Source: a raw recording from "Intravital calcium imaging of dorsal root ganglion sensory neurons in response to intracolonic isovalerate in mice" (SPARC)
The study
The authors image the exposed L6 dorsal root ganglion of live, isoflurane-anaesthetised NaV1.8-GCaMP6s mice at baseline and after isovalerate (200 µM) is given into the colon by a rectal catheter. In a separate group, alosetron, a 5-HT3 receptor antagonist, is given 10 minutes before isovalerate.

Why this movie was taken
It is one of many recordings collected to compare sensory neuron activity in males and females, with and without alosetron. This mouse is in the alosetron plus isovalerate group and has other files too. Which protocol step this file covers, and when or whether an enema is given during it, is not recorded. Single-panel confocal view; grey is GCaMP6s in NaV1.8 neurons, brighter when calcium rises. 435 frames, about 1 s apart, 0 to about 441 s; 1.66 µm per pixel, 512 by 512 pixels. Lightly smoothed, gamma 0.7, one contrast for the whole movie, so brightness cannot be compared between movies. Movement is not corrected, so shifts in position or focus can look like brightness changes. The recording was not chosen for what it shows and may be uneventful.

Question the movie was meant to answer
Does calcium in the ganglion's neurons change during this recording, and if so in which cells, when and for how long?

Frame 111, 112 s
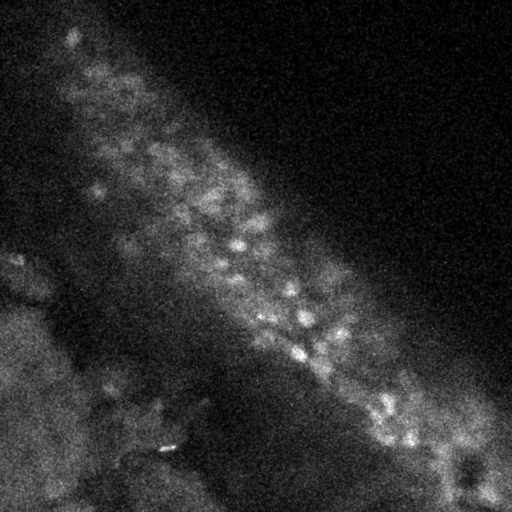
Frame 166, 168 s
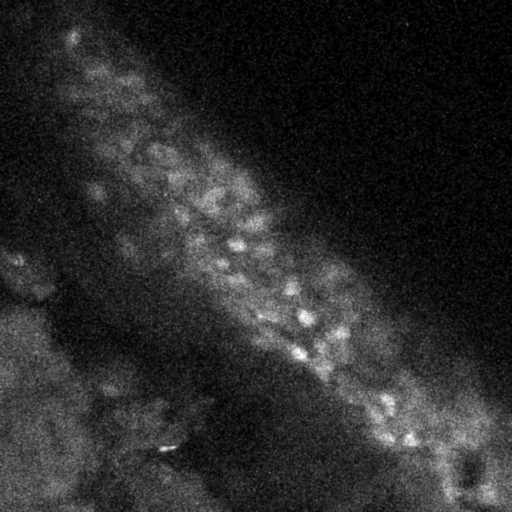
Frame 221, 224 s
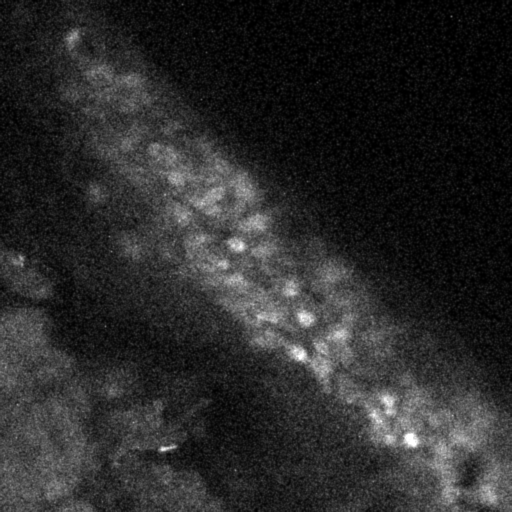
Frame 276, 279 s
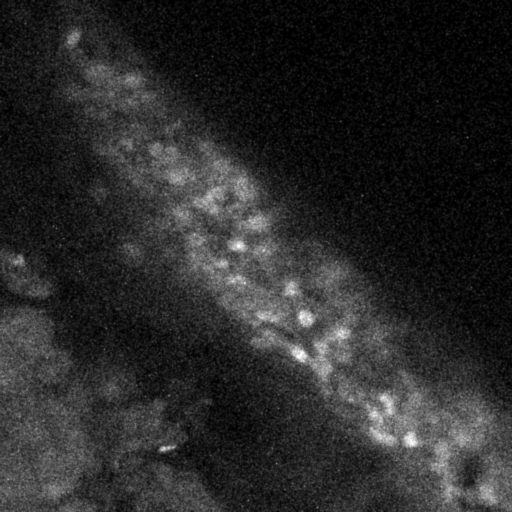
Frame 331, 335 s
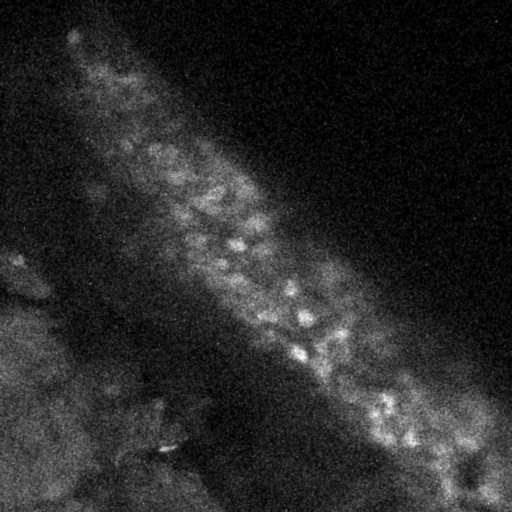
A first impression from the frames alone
The same widely spaced neurons fire together in two brief episodes about two minutes apart. Seen: at 175-176 s three somata spread over about 320 µm start within about one second. At 295-301 s at least eight somata over about 560 µm rise, including the same three, with a smaller second round at 313-319 s. Silent cells lie between them and the tissue does not shift. Established: separate sensory somata have no direct synapses, and each clears its calcium in seconds after firing. Inference: repeat membership suggests a shared peripheral input, such as colon or bladder contraction, a luminal stimulus or an anaesthetised movement. It argues against local spread. The source is unknown because the protocol step is not recorded.

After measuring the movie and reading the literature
Scattered sensory neurons fire together twice
In one recording from an anaesthetised mouse, the same four widely separated sensory neurons lit up together twice, about two minutes apart, which chance does not explain; a shared trigger somewhere in the body is the likeliest reason but was not tested.

First, what could not be tested. No organ pressure, muscle recording, stimulus time, tracer or nerve block comes with this movie, so the cause of these bursts is inferred throughout.

Sensory neurons in a ganglion have separate endings in the body. When several distant ones fire at once, the simplest reading is that one bodily event reached them all. In this movie 32 of 168 regions were active. Four somata up to 360 µm apart start at frames 172-174, and the same four start again at 294-296 with three others, spanning 610 µm. One of the four is weak in the first episode.

The second burst exceeds chance (seven onsets in 3 s, p = 0.0003), as does the repeat (four shared cells, p = 0.0003). Both survive removal of smaller neighbours within 50 µm, and removal of the weak cell, which leaves three shared cells at p = 0.002-0.004. The first episode alone does not exceed chance (p = 0.31).

Artefact is unlikely. Shifts stay below 0.2 pixel, muscle is steady, and no region shows a negative event. The export is smoothed and single-plane, which could blend neighbours but not create rises far apart with silent cells between.

The other recordings limit the claim. Image3 shows the same field. It has its own burst, but three of the four repeat cells stay silent throughout; two of these are clearly in the same focus, the third less certainly. Scattered bursts hold in 3 of 5 other movies after the neighbour control. Image5 fails it, and the female movie falls to p = 0.086. Repeat membership is clear in none of the five; 15-1c is weak, with movement at its first burst.

Shared peripheral drive remains the best explanation (about 70%). In the second episode some cells lead by 3-5 s and others trail, which fits a stimulus that builds or travels. An enema or catheter touch fits as well as a contraction, since the protocol step is unrecorded. Clustered firing described in injured ganglia involves adjacent cells and was absent in sham mice, so it fits less well.

The nearest known result is contraction-locked firing of rat L6 bladder afferents; colorectal afferents are known to be scattered through L6. What is left is one in vivo example without an identified source. The record does not mention it, and the source paper could not be read. I score it as a confirmed observation of a known kind, of modest interest: counts of active neurons may include shared events, but this movie cannot show how often.

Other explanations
1. Experimenter event (enema, catheter touch). A form of peripheral drive. For: the protocol includes enemas. Against: two brief bursts 121 s apart. Untested; about 25%, counted within the 70%.
2. Ganglion-intrinsic synchrony (vascular motion, sympathetic or glial input). For: clustered firing is published, and the exposed ganglion could be irritated. Against: published clusters are of adjacent cells in injured ganglia, never in sham. Untested; about 15%.
3. Chance among independently active cells. Against: p = 0.0003 for the burst and for the repeat. For: episode 1 alone p = 0.31; members with many events, (418,438) and (206,208), may join by chance. About 5%.
4. Movement or focus. Against: sub-0.2 px shifts, stable muscle, no negative ROI events, isolated cells rising 0.7-2.4. For: frame 296 is among the larger shifts; axial movement was not measured directly. About 3%.
5. Optical spill from bright cells. Excluded by distance for the four repeat cells; possible for (330,359), 22 px from (341,340), and likely for (404,440) next to (418,438). It or close neighbours probably made the Image5 burst. About 2% for the main claim.
Unassigned: about 5%.

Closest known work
Nearest: PMC5739434 (opened, passages): rat L6 dorsal-root bladder afferents fire in time with spontaneous transient bladder pressure rises. Same: L6 afferents driven together by brief organ contractions. Differs: single fibres with pressure recorded. Left as new: only an in vivo mouse example of four scattered somata co-firing twice, without an identified source.
PMC6513768 (opened, passages): ex vivo GCaMP6f, 791 mouse colorectal afferents, 90.8% in L6, most classes widespread. Same: scattered L6 somata share a colorectal stimulus. Differs: ex vivo, evoked.
PMC12140901 (opened, passages): clustered firing in injured DRG, linked to vascular motion. Same: in vivo sporadic co-firing. Differs: adjacent cells, nerve injury, absent in sham.
PMC11017743 (opened, passages): in vivo L4 DRG spontaneous activity, silenced by nerve lidocaine. Differs: inflammation model; no passage on synchrony was returned.
PMC13257258 (opened, passages): review of the source study.
PMC3791392 (not opened, abstract): stretch-activated firing of afferent endings in mouse colon.

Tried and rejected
Went against the reading: episode 1 alone is within chance; a fixed assembly is rejected, as three of four repeat cells are silent in Image3; the Image5 burst vanishes when close neighbours are removed; the female movie is borderline, then p = 0.086; repeat membership is not clear in any other movie; (447,413) is weak in episode 1.
Not claimed: a two-minute rhythm from two episodes, a sex difference, or an alosetron effect.
Processing: the movie is an 8-bit, lightly smoothed, gamma-0.7 export in one focal plane. Smoothing could merge neighbours and make onsets look closer, but not create rises 100 µm or more apart with silent cells between. ROIs were partly chosen by their events; the shuffles keep each cell's events and test only timing. The ROI and threshold settings were mine; the repeat count held at 4, 5 and 6 SD.
Failed or replaced: the first event scan was mostly dark-background noise (replaced by 7); a check returned nothing and was rerun (26, 30); Image5 could not be matched cell by cell (correlation 0.29).

